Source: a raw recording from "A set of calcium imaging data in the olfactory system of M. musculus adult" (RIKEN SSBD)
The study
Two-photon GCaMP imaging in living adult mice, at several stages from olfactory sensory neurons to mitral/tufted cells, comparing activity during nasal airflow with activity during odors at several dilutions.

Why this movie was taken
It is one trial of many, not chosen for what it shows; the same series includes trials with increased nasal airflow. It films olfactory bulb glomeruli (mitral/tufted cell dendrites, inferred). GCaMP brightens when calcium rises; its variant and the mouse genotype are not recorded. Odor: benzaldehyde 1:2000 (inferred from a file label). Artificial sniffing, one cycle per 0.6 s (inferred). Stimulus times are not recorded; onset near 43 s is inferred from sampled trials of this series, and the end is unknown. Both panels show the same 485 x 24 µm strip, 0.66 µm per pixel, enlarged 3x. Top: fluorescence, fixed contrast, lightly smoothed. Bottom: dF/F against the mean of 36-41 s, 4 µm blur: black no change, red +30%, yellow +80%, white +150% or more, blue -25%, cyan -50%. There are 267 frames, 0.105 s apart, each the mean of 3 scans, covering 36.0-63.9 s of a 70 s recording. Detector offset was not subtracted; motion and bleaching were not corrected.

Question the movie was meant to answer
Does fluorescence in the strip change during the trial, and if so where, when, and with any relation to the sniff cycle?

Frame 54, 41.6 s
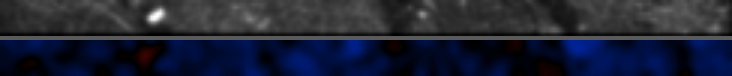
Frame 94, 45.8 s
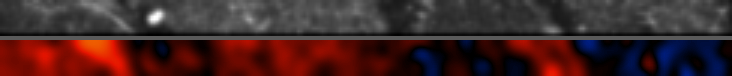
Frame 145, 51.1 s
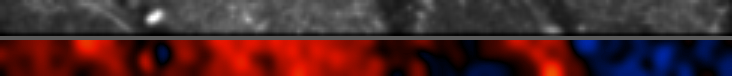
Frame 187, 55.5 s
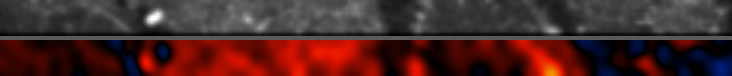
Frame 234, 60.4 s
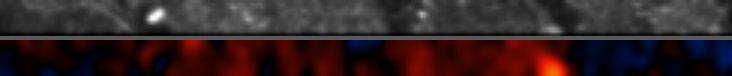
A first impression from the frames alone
One 'glomerular stretch' may hold two compartments, one leaning to airflow and one to odor. The notes treat this stretch as one unit, but its gains are uneven in a way that follows stimulus and sniff phase. Before odor, airflow crests (37.6, 40.7 s) are strongest in the part next to the bright body. During odor, that part is the weaker one in several frames (45.5, 48.0, 52.7 s), while the rest, toward the first gap, carries the stronger gain. At 55.1 s the near part is as bright as the rest, when the purely airflow-driven stretch beyond the second gap also crests; by 55.5 s the far part dominates. After odor, the near part leads again (59.9 s). Inference: two glomeruli, or dendrites of different cells in one glomerulus, could be averaged together here. The odor-linked delay could then partly be a change in which compartment dominates the average, with little retiming of any one dendrite.

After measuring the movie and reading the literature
One patch answers airflow better than odor
In one odor trial and one airflow trial of the same mouse olfactory bulb field, a patch about 10 micrometres wide brightened normally with stronger airflow but only about half as much as its surroundings with odor, while its sniff-linked pulses shifted later with odor just as much as the rest.

The reader saw uneven gains along one sniff-pulsing stretch and proposed two compartments, one leaning to airflow and one to odor, whose changing balance could mimic the odor-linked delay. Repeated odor trials, a border marker and cell labelling, which the claim needs, are not available. What follows is one patch in one field, with one trial per stimulus.

The unevenness is real. During odor the part near the bright body is weaker than the far part in 20 of 20 cycles, against 6 of 12 before and 5 of 11 after. In the airflow step of the second movie, which shows the same field, both rise equally, 0.61 and 0.63. But the common signal holds 96% of variance, and late in the trials the near/far ratios no longer differ, 0.77 and 0.80.

The lasting difference is a patch about 10 µm wide. Its gain relative to the far part is 0.54 with odor and 0.94 with airflow. It was first picked by eye, so I chose it again in one half of the data and tested it in the other: it was the lowest of 68 overlapping positions both times.

The reader's airflow half does not hold. Before odor the near part's sniff amplitude is slightly smaller than the far part's. Frames where it leads belong to occasional cycles, 5 of 22 here and 4 of 22 in the airflow movie. Their relation to airflow is unclear, because the correlation with the airflow-only stretch is weak here and strongly negative in the other movie.

The delay is not a change of dominance between these parts. All 14 bins shift by 45-72 degrees, and reweighting alone predicts less than half a degree. Signals intermingled within each bin could still add up to a delay.

Could processing or tissue movement have made the patch? In-plane shifts change it by at most 2%. Averaging three scans and smoothing blur it but do not favour one stimulus. Focus is the serious doubt: the image pattern departs from baseline during the odor trial, also in a weakly responding stretch, and the deficit correlates 0.59 with that. Against this, the deficit follows odor gain more closely (-0.74) and is near zero at 57-59 s while the pattern is still disturbed.

The likeliest reading, about even odds, is unequal weighting of sister mitral/tufted dendrites or a poorly odor-driven process in one glomerulus. The mechanism is untested. The nearest opened paper shows sister tufted cells with different inhalation-linked timing; what would be new is a patch with low odor gain and normal airflow gain. The source paper could not be read.

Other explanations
1. Focus or tissue change during the odor trial (about 20%). For: the fine image pattern departs from baseline in that trial, not only where signal rises. In the weakly responding third stretch it falls from 0.98 to 0.91-0.95 during and just after odor (0.98-0.99 in the airflow trial), and in the right stretch to 0.64-0.71 at 54-59 s. Across 15 windows the patch deficit correlates 0.59 with the third stretch's pattern match and 0.44 with the patch region's own. Against: the deficit correlates more with neighbour odor gain (-0.74), is near zero at 56.8-59.2 s while the pattern is still disturbed (0.91-0.93 in the patch region; third stretch 0.93-0.95), and in-plane shifts of 1-2 px change the patch by at most 2%. Not excluded.

2. Trial-to-trial state rather than stimulus type (about 15%): one trial of each cannot separate these.

3. Two glomeruli meet in the stretch (about 10-15%). For: about 145 µm long; early near/far difference. Against: a notch with partly recovered bins on both sides, no step; near and far correlate 0.84-0.95 in most windows (0.59 at 56-60.5 s, which goes against this); every bin shifts phase alike. No border marker is available.

4. In-plane drift: about 1-1.6 px in x in the odor movie, y 0.67 px at the body; raw near-minus-far correlates 0.43 with y, at most 0.11 once high-passed. Too small for the patch.

5. Offset or unresponsive light: cancels in the odor/airflow ratio of one bin. It can explain the place at x about 260-272, low for both stimuli.

6. Airflow-locked and later odor-locked signals mixed inside every bin could add up to the delay without retiming of any dendrite. Not excluded.

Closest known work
Nearest: PMC6597857 (opened, passages). Artificial inhalation and two-photon imaging; sister tufted cells of one glomerulus differ in onset, time to peak and duration. Same: diversity within one mitral/tufted glomerulus. Differs: somata and odor timing; no airflow-versus-odor gain per dendritic patch in the passages read. Left as new, if it holds: one subglomerular patch with about half the relative odor gain and normal airflow gain, without different odor-linked phase shift.

PMC5890244 (opened, passages): sister M72 mitral/tufted cells respond diversely to most ligands, uniformly to the strongest. Differs: spikes, no spatial map, no airflow step.

PMC6265328 (opened, passages): axonal microdomains with distinct odor tuning in about 5% of glomeruli of OMP+/- and OMP+/+ mice, 25% without OMP. Differs: axon input, mixed receptors, no airflow or sniff phase.

PMC6397951 (not opened; abstract): narrowly confined onset latencies in interneurons of one glomerulus; a contrast case.

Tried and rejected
Near part leaning to airflow in absolute terms: rejected (airflow step 0.614 near, 0.627 far). Spatial compartment dominance as cause of the delay: rejected (14 of 14 bins shift; reweighting predicts <0.5 deg). In-plane shift and pixel noise as cause of the patch: rejected. Focus change: tested, weakened, not rejected. My earlier claim that the isolated near events are unrelated to airflow: withdrawn, since the airflow movie gives r = -0.85 and -0.55 with the right stretch. Bin-to-bin unevenness alone: ordinary (CV 0.20 here, 0.19 and 0.18 in other stretches). First registration script failed on a library option, rerun in a check.

